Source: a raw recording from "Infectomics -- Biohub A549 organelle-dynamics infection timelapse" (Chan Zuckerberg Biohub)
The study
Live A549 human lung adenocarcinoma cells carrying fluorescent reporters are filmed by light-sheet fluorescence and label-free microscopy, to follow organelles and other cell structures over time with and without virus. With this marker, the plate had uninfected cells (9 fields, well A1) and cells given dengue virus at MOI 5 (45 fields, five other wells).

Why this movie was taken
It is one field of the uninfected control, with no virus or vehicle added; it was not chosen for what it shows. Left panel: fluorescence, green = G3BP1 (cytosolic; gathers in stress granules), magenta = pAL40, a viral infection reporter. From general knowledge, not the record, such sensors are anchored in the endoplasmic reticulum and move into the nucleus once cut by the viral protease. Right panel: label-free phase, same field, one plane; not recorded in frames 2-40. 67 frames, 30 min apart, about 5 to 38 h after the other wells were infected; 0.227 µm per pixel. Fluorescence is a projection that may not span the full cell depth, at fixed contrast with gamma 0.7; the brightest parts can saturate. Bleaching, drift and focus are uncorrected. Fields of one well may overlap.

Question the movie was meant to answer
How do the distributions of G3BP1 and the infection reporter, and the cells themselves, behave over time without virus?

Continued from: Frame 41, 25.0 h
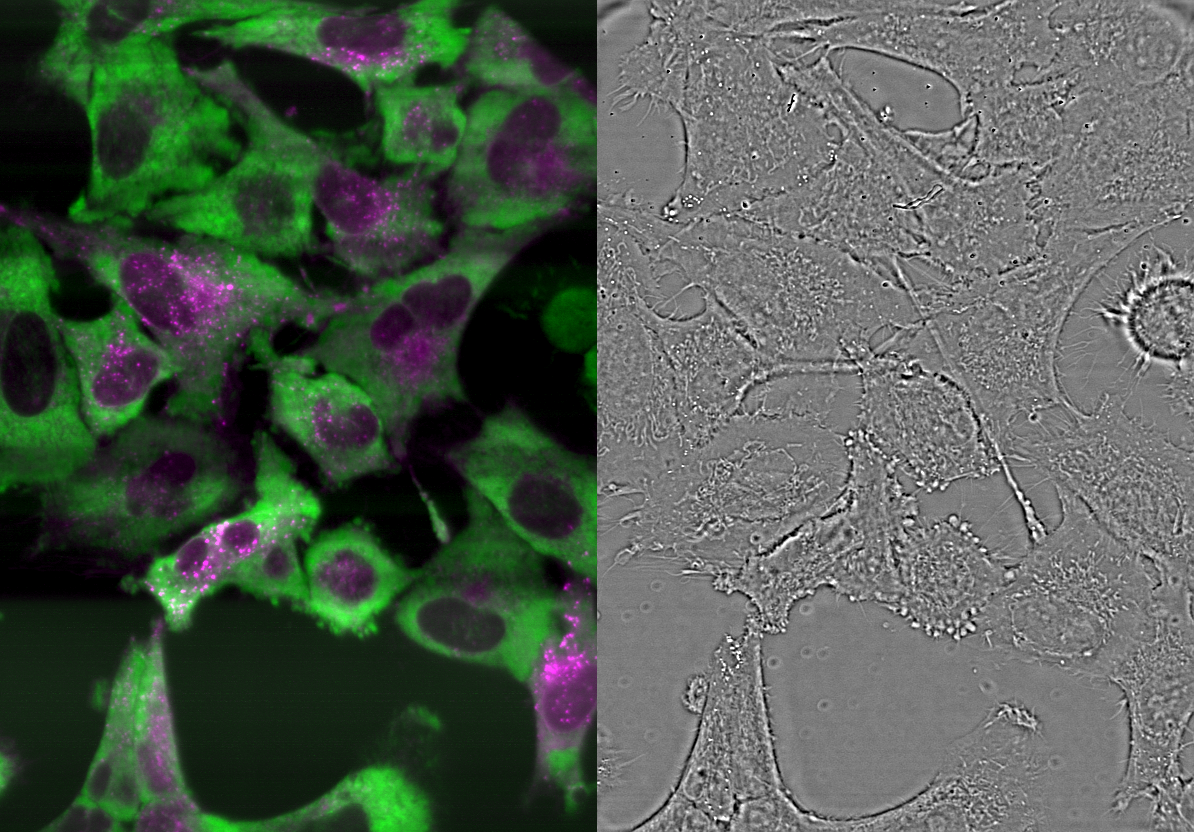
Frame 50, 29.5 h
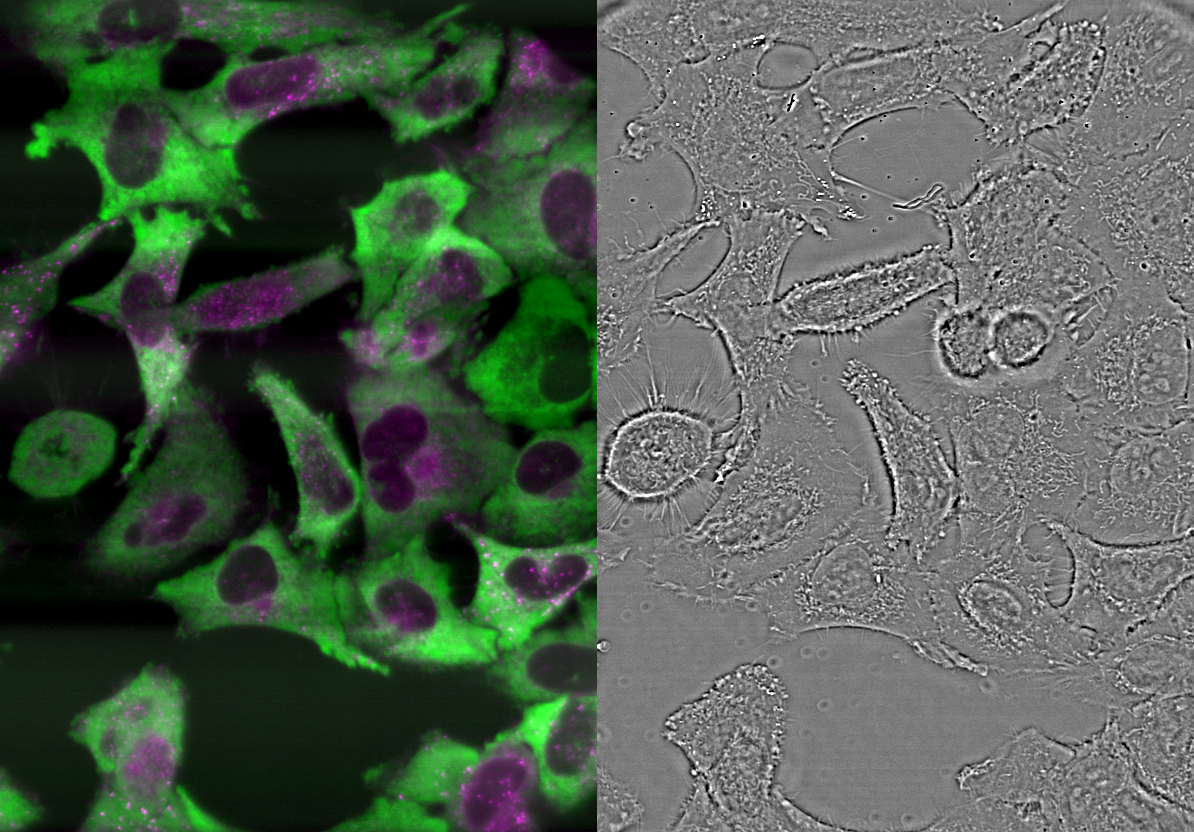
Mitosis recurs in this uninfected sheet: two cells divide and another enters division. At the right edge, a flat cell in the lower part of the island rounds at 25.5 h, with G3BP1 mixed around a thin dark line that is probably a metaphase plate. By 26 h it has become a lobed, blebbing cluster, and from 26.5 h flat cells with nuclei lie there. The reporter-rich cell above the multinucleate neighbour is spread at 28 h and by 28.5 h has rounded and lost its dark nucleus. It is tall at 29 h, with a bar across it in phase, and by 29.5 h it is two touching spheres, as in cytokinesis. They look dim probably because they rise out of the projected depth. At the left edge, a broad cell with an oval interphase nucleus at 29 h rounds within 30 minutes onto radiating retraction fibres, and G3BP1 now surrounds a small, irregular dark centre.

The nearly reporter-free round cell flattens at 25.5 h and is spread by 26 h with a large, lobed nuclear area, so it survives. No cleavage is visible, but the field edge cuts it off; it may have left mitosis without dividing.

The earlier daughters both lie flat with interphase nuclei by 26 h, supporting the hidden sister's identity. The two-lobed cell stretches across them, then shortens and settles to their right. G3BP1 forms no evident granules.

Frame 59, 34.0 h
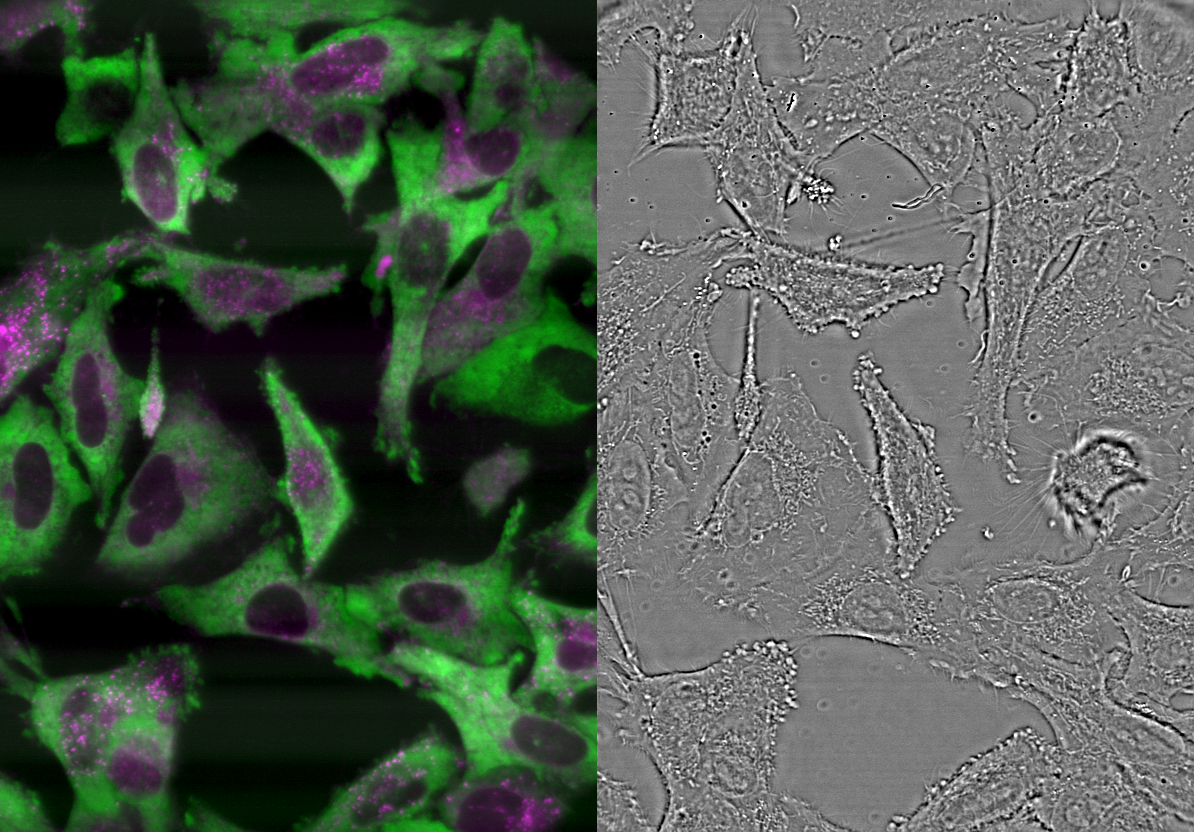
Division completes on two fronts in this uninfected sheet, and two more cells round up. The rounded left-edge cell becomes small, blebbing bodies by 30 h, and by 30.5 h two neighbouring cells with nuclei spread there, confirming its mitosis. The two touching spheres also disappear by 30 h, when reporter-rich cells with interphase nuclei lie in their place, probably the re-spread daughters. At upper right, a cell rounds at 31–31.5 h on retraction fibres, with G3BP1 mixed around a small dark centre; it is flat by 32 h, and two nuclei lie there by 32.5 h, so it probably divides too. The multinucleate cell, still flat at 33 h, is round at 33.5 h with G3BP1 filling it around a small dark centre, and by 34 h its outline is indented and irregular. This fits mitosis reaching cleavage, although both products are not yet clear.

Migration also seems to tear a cell. As the narrow-waisted left-hand cell moves its nucleus and puncta upward, and another cell crosses its waist, its rear stays behind from about 31 h as a small spindle without a visible nucleus, trailing a thin thread. Both signals are bright there, probably from compacted cytoplasm rather than stress granules. Meanwhile a G3BP1-bright cell of the right island swaps its sideways process for a long downward arm. Elsewhere G3BP1 remains dispersed.

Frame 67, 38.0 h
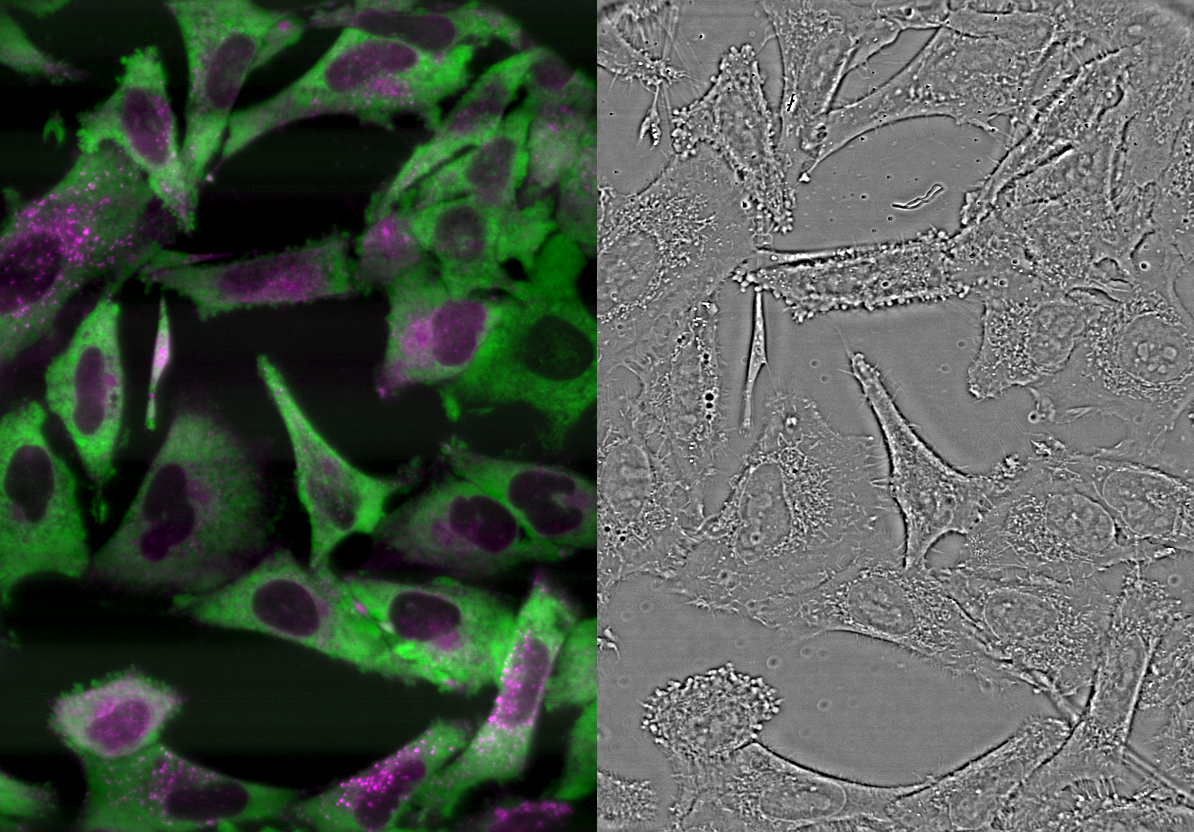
Division continues in this uninfected sheet, and the multinucleate cell proves able to divide. The cell that had rounded by 34 h lies at 34.5 h as two spread cells, each with one large, indented nucleus, and phase shows a boundary between them from 35 h to the end; one binucleate or multilobed cell has become two mononucleate ones.

In the right island, the G3BP1-bright cell has withdrawn its long arm by 35 h. Its nuclear area turns patchy at 35.5 h, probably as the envelope opens, and the cell is round by 36 h. Two touching spheres at 36.5 h mark cytokinesis, and flat cells with interphase nuclei occupy the site by 37.5 h. A cell at upper left rounds at 34.5 h; at 35 h two blebbing bodies touch there, and by 35.5 h separate nucleated cells are spreading, so it divides too.

The torn-off spindle still holds both signals without a visible nucleus. It loses its long thread and tapers at both ends, so it probably remains a sealed, contractile cytoplast. At lower left, a cell contracts into a blebbing mound as its neighbour slides away; it keeps an intact interphase nucleus, so this is not mitosis, and its fate is unresolved.

G3BP1 stays dispersed and reporter mainly punctate with faint nuclear haze to the end, despite repeated mitosis, contraction and tearing.

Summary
These uninfected A549 cells form a motile, proliferating sheet in which G3BP1, an RNA-binding protein that condenses into stress granules when translation stalls, stays mostly dispersed in the cytoplasm from 5 to 38 h. The infection reporter remains mainly in vesicle-like puncta beside nuclei, with varying faint nuclear haze.

Between 5 and 14.5 h, cells extend processes, retract tails and crowd into the central gap, and one probably divides at 12–13 h. By 19 h a cell has rounded, blebbed and respread, showing that contraction can be reversible. Clearer divisions follow from 22.5 h. Between 23.5 and 24.5 h one cell passes from interphase through a probable metaphase plate to cytokinesis. G3BP1 mixes through the mitotic cell once the nuclear envelope opens, and daughter nuclei exclude it again by 25–26 h. Further divisions, some only probable, follow at about 25.5–26.5, 28.5–30.5 (two), 31–32.5, 33.5–34.5, 34.5–35.5 and 36–37.5 h. A migrating cell has left behind an apparently anucleate fragment by about 31 h. At 38 h one cell is a blebbing mound with an intact nucleus, its fate unknown.

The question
Without virus, G3BP1 stays diffuse and cytoplasmic, the reporter stays mainly punctate, and the cells keep migrating, reshaping and dividing. The 5, 14.5, 23.5, 29.5 and 38 h frames show this, and the 22.5 and 24–25 h frames show that division redistributes G3BP1 without evident granules. The typical nuclear-to-cytoplasmic reporter ratio stays at about 0.65–0.85 throughout; by the same measure, one infected field rises above 4 by 14.5 h. Compact G3BP1 spots number about 0.4–4 per 1000 µm² of cell area here, against about 30 late in that infected field, where their identity is unknown. The movie answers the question clearly for gross behaviour in this field, but only partly for absolute quantity: cytoplasmic G3BP1 signal falls by about 30% by 14.5 h, possibly from bleaching, and focus and cell thickness also confound intensity. Scattered double-labelled spots (5 h) cannot be assigned to granules or degradative vesicles, and no stressor was applied. One control and one infected field cannot establish what dengue virus changes in general.

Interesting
1. Reporter puncta and nuclear haze occur without virus, while one cell in the right island appears nearly reporter-free from 5 to 38 h. The puncta may be lysosomal; the haze may be leak, basal cleavage or out-of-focus signal. I am confident of the pattern, and that it falls far below the nuclear filling of the infected field, but not of its cause. Lysosome and ER markers, optical sections and a cleavage-resistant reporter would test it.

2. Lobed or multiple nuclei are common at 5 h, but oval nuclei predominate at 38 h. A multinucleate cell divides at 33.5–34.5 h into two cells with one large nucleus each, so division can itself remove multinucleate cells from the count; migration may also have changed who is in view. The reporter-free cell rounds at 23.5–25 h and respreads with a lobed nuclear area and no visible cleavage, so the opposite, mitotic exit without division, is also possible. A histone marker, lineage tracking and counts across the nine fields would separate these.

3. The torn-off spindle keeps both signals and tapers for hours, probably as a sealed cytoplast. I am fairly sure it lacks a nucleus. A DNA dye, a membrane-integrity dye and a translation assay would test this, and arsenite would show whether its G3BP1 can still condense.

